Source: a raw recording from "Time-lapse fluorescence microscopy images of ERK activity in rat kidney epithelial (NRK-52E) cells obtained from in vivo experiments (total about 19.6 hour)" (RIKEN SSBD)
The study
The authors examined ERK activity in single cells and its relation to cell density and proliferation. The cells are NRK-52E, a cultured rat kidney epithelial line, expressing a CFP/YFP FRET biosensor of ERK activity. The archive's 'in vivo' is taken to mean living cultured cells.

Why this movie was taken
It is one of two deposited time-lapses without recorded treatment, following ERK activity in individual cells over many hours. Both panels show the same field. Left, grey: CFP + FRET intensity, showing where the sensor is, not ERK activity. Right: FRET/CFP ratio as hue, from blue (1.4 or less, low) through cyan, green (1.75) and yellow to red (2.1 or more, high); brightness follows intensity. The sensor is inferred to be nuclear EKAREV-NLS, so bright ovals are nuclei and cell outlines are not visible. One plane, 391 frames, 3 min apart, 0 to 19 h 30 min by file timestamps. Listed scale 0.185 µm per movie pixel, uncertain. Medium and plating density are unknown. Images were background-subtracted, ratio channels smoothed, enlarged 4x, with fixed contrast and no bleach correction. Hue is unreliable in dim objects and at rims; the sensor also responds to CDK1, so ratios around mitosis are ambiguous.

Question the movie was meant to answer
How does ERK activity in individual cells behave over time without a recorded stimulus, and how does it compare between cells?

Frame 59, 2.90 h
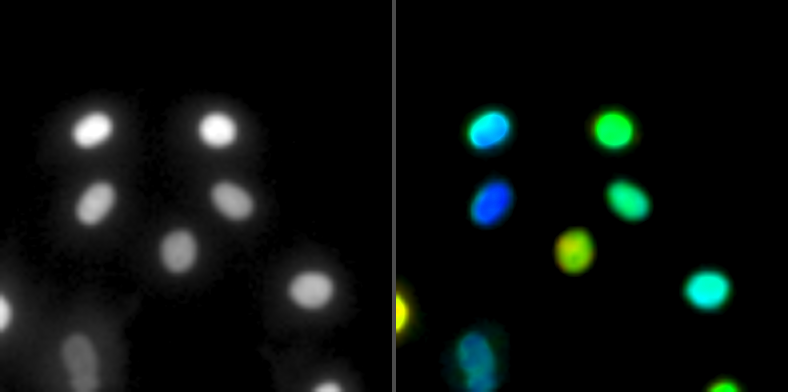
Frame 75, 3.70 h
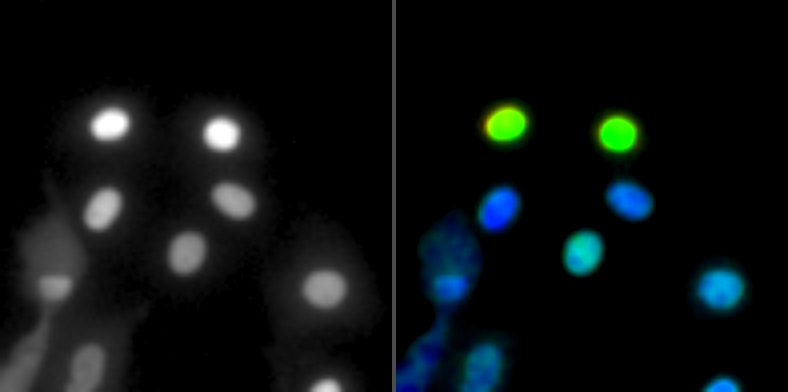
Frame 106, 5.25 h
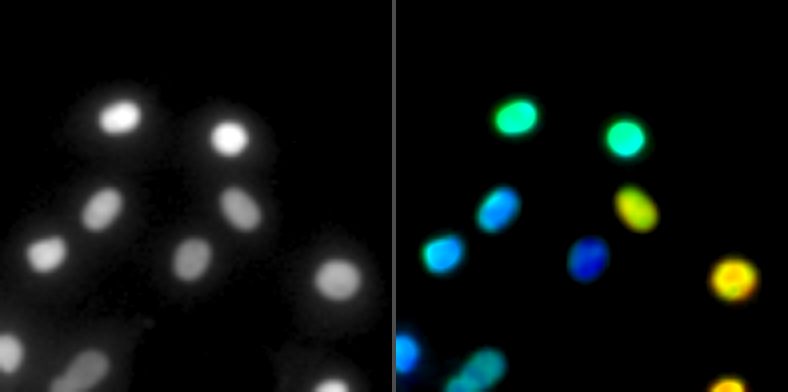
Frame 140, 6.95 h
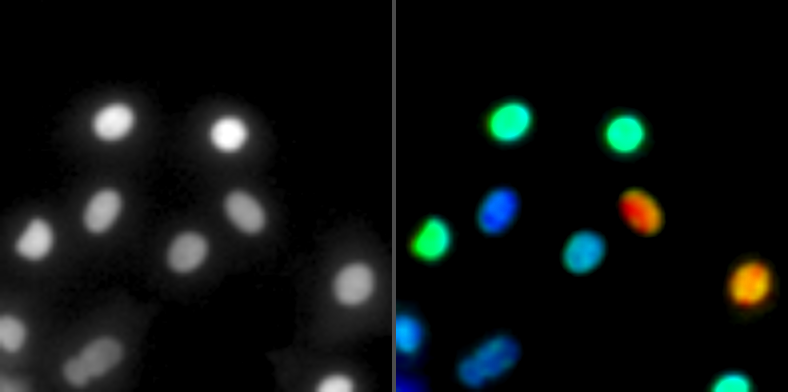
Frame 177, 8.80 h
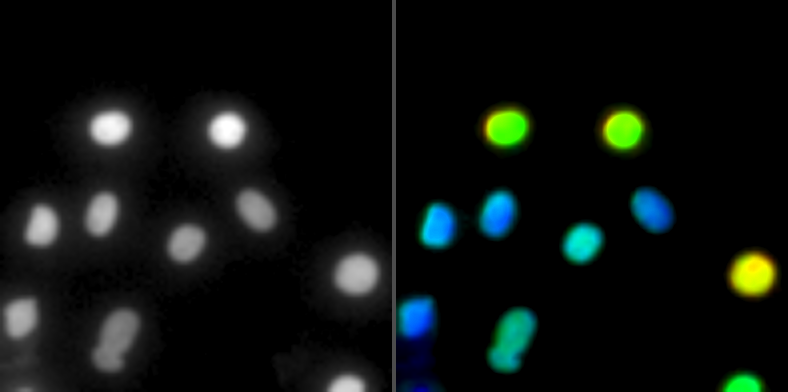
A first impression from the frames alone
Repeated interphase leakage of the nuclear sensor, with recovery, in four cells of an unconfined epithelial culture. Seen: sensor leaves the nucleus within one or two frames, fills a broad flat cell, and returns over tens of minutes to the same single nucleus (clearest at 5.95-6.95 h and 15.55-16.1 h). At 3.3 h one nucleus bulges just before leaking. Established: in other cells, envelope rupture lets NLS cargo escape and repair allows re-import. Inference: these cells rupture and repair spontaneously, perhaps under actin compression while spread thin. The background does not mention this. It also contaminates nuclear ERK readouts, because a ratio taken during a leak mixes compartments. Light damage is an alternative cause.

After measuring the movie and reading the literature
Some nuclei leak and refill without dividing
In one film of rat kidney cells growing in a dish, 6 of 15 closely followed nuclei suddenly spilled a nuclear protein into the cell body and took it back over tens of minutes without dividing, three of them more than once.

The tests that would settle this, a membrane-damage marker (cGAS or BAF), an independent nuclear reporter, light-dose control and actomyosin inhibition, cannot be run on these files, and there is no independent replicate: sample1 is a crop of sample2. What follows concerns one recording.

A nucleus keeps its proteins in because its envelope is sealed. Here 6 of 15 long-followed interphase nuclei lose that separation and regain it, in about 291 cell-hours; 9 never do. All four cells named by the first reader are among them. The right-edge cell is clearest: between frames 119 and 120 its nuclear sensor falls by 63%, a flat cell body lights up, and the sensor returns to the same single nucleus over the next hour or so. It had leaked four times before. Both daughters of the division leak hours later, once strongly each. A dim, dented nucleus fluctuates repeatedly; its exact count is uncertain.

Processing is unlikely to have made this. The movie is single-plane, cropped, background-subtracted and smoothed, but not averaged over time, and contrast is fixed. Neighbours keep their brightness, and in the uncropped view a wide box keeps 94-103% of its light at six large leaks while the nuclear region loses 12-35%. One plane could hide changes in height, and cropping explains part of the 4-12% loss in sample1. Mitosis is in the film and looks different.

Rupture and repair is by far the best reading, but inferred. A bulge before leaking is weaker than it looked: by eye in five cells, measurably in 4 of 10 events in 3 cells, although above chance as a group (p about 0.001). Several leakers have persistently irregular nuclei; the right-edge one does not.

The cause is untested. Nuclear area and brightness do not separate leakers from others, actin and cell height are invisible, and light damage as a trigger remains open. Nor do leaks bias the ERK ratio demonstrably: a slight early dip of about 2 SD and nothing later, over 26 events.

The nearest paper opened, PMC4962089, describes spontaneous repeated ruptures with similar recovery in wild-type and lamin-deficient HT1080 cells. What remains as possibly new is only the setting, an unperturbed kidney epithelial line, and I could not search specifically for it. The source paper was not readable. This is a solid observation of a known kind.

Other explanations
1) Focus, lamp or drift (<2%): neighbours steady and wide-box light kept.
2) Mitosis (<2%): no division follows; true mitoses in the same film look different.
3) Regulated export or import failure (~6%; up to ~20% for the dim cell's small fluctuations): one-frame loss of up to two thirds argues against it, but no export inhibitor or second reporter exists.
4) Light damage as TRIGGER of true ruptures (~30%, compatible with the main reading): no dose control. Against simple cumulative dose: right-edge cell's large leaks cluster at 51-120, the dim cell leaks from early on, 9 of 15 nuclei never leak.
5) Sensor overexpression or pre-existing lamina defect (open): brightness does not separate groups (p=0.69). Lower daughter, upper daughter and dim cell have persistently irregular outlines (median contour deviation 0.09-0.12 versus 0.04-0.06 in the non-leakers), but the right-edge leaker is regular (0.04).

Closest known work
NEAREST, OPENED (passages): PMC4962089. Same: spontaneous repeated NLS-marker loss and recovery, including wild-type HT1080, recovery half-time 23 +/- 35 min (here about 11-27 min). Differs: tumour or lamin-mutant cells, 5-10% of wild-type cells in 3 h, and none ever seen by those authors in normal fibroblasts.
PMC13761373 (opened, passages): bleb usually first, then repeated rupture, 2.2 per bleb in wild type. Here a measurable bulge precedes only 4 of 10 events.
PMC7529418 (opened, passages): review; lamin-deficient and tumour cells, RPE-1 in constricted migration.
PMC8657813 (opened, passages): interphase rupture and repair under cytoskeletal force in HT1080/HeLa; cites Hatch & Hetzer 2016, not read.
PMC5527285 (abstract only).
LEFT AS NEW: only the setting, NRK-52E on a dish with no recorded perturbation. Searching for NRK-specific reports was not possible, so even that is 'not found', not 'absent'.

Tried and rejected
- Sample2 as replicate: same recording.
- 'Bulge before every leak': narrowed; 4 of 10 events pass, including two of the right-edge cell's five; three events that looked bulged by eye (sample2 238, 268, 440) do not reach the 90th percentile.
- Rupture biasing the ERK ratio: over 26 events -0.04 in the first 4 frames (null 0.00 +/- 0.02, about 2 SD) and 0.00 over frames 5-20 (null 0.01 +/- 0.02); large events go both ways. Contamination of readouts not demonstrated.
- Leakers larger or brighter: no.
- Excluded detections: mitosis at sample2 36, 48 and 201; probable overlap at 216.
- Nuclear-drop-only detection: gives 7 hits in 3,565 control frames, so the ring rise is required.
- NRK and Hatch & Hetzer searches: quota used.

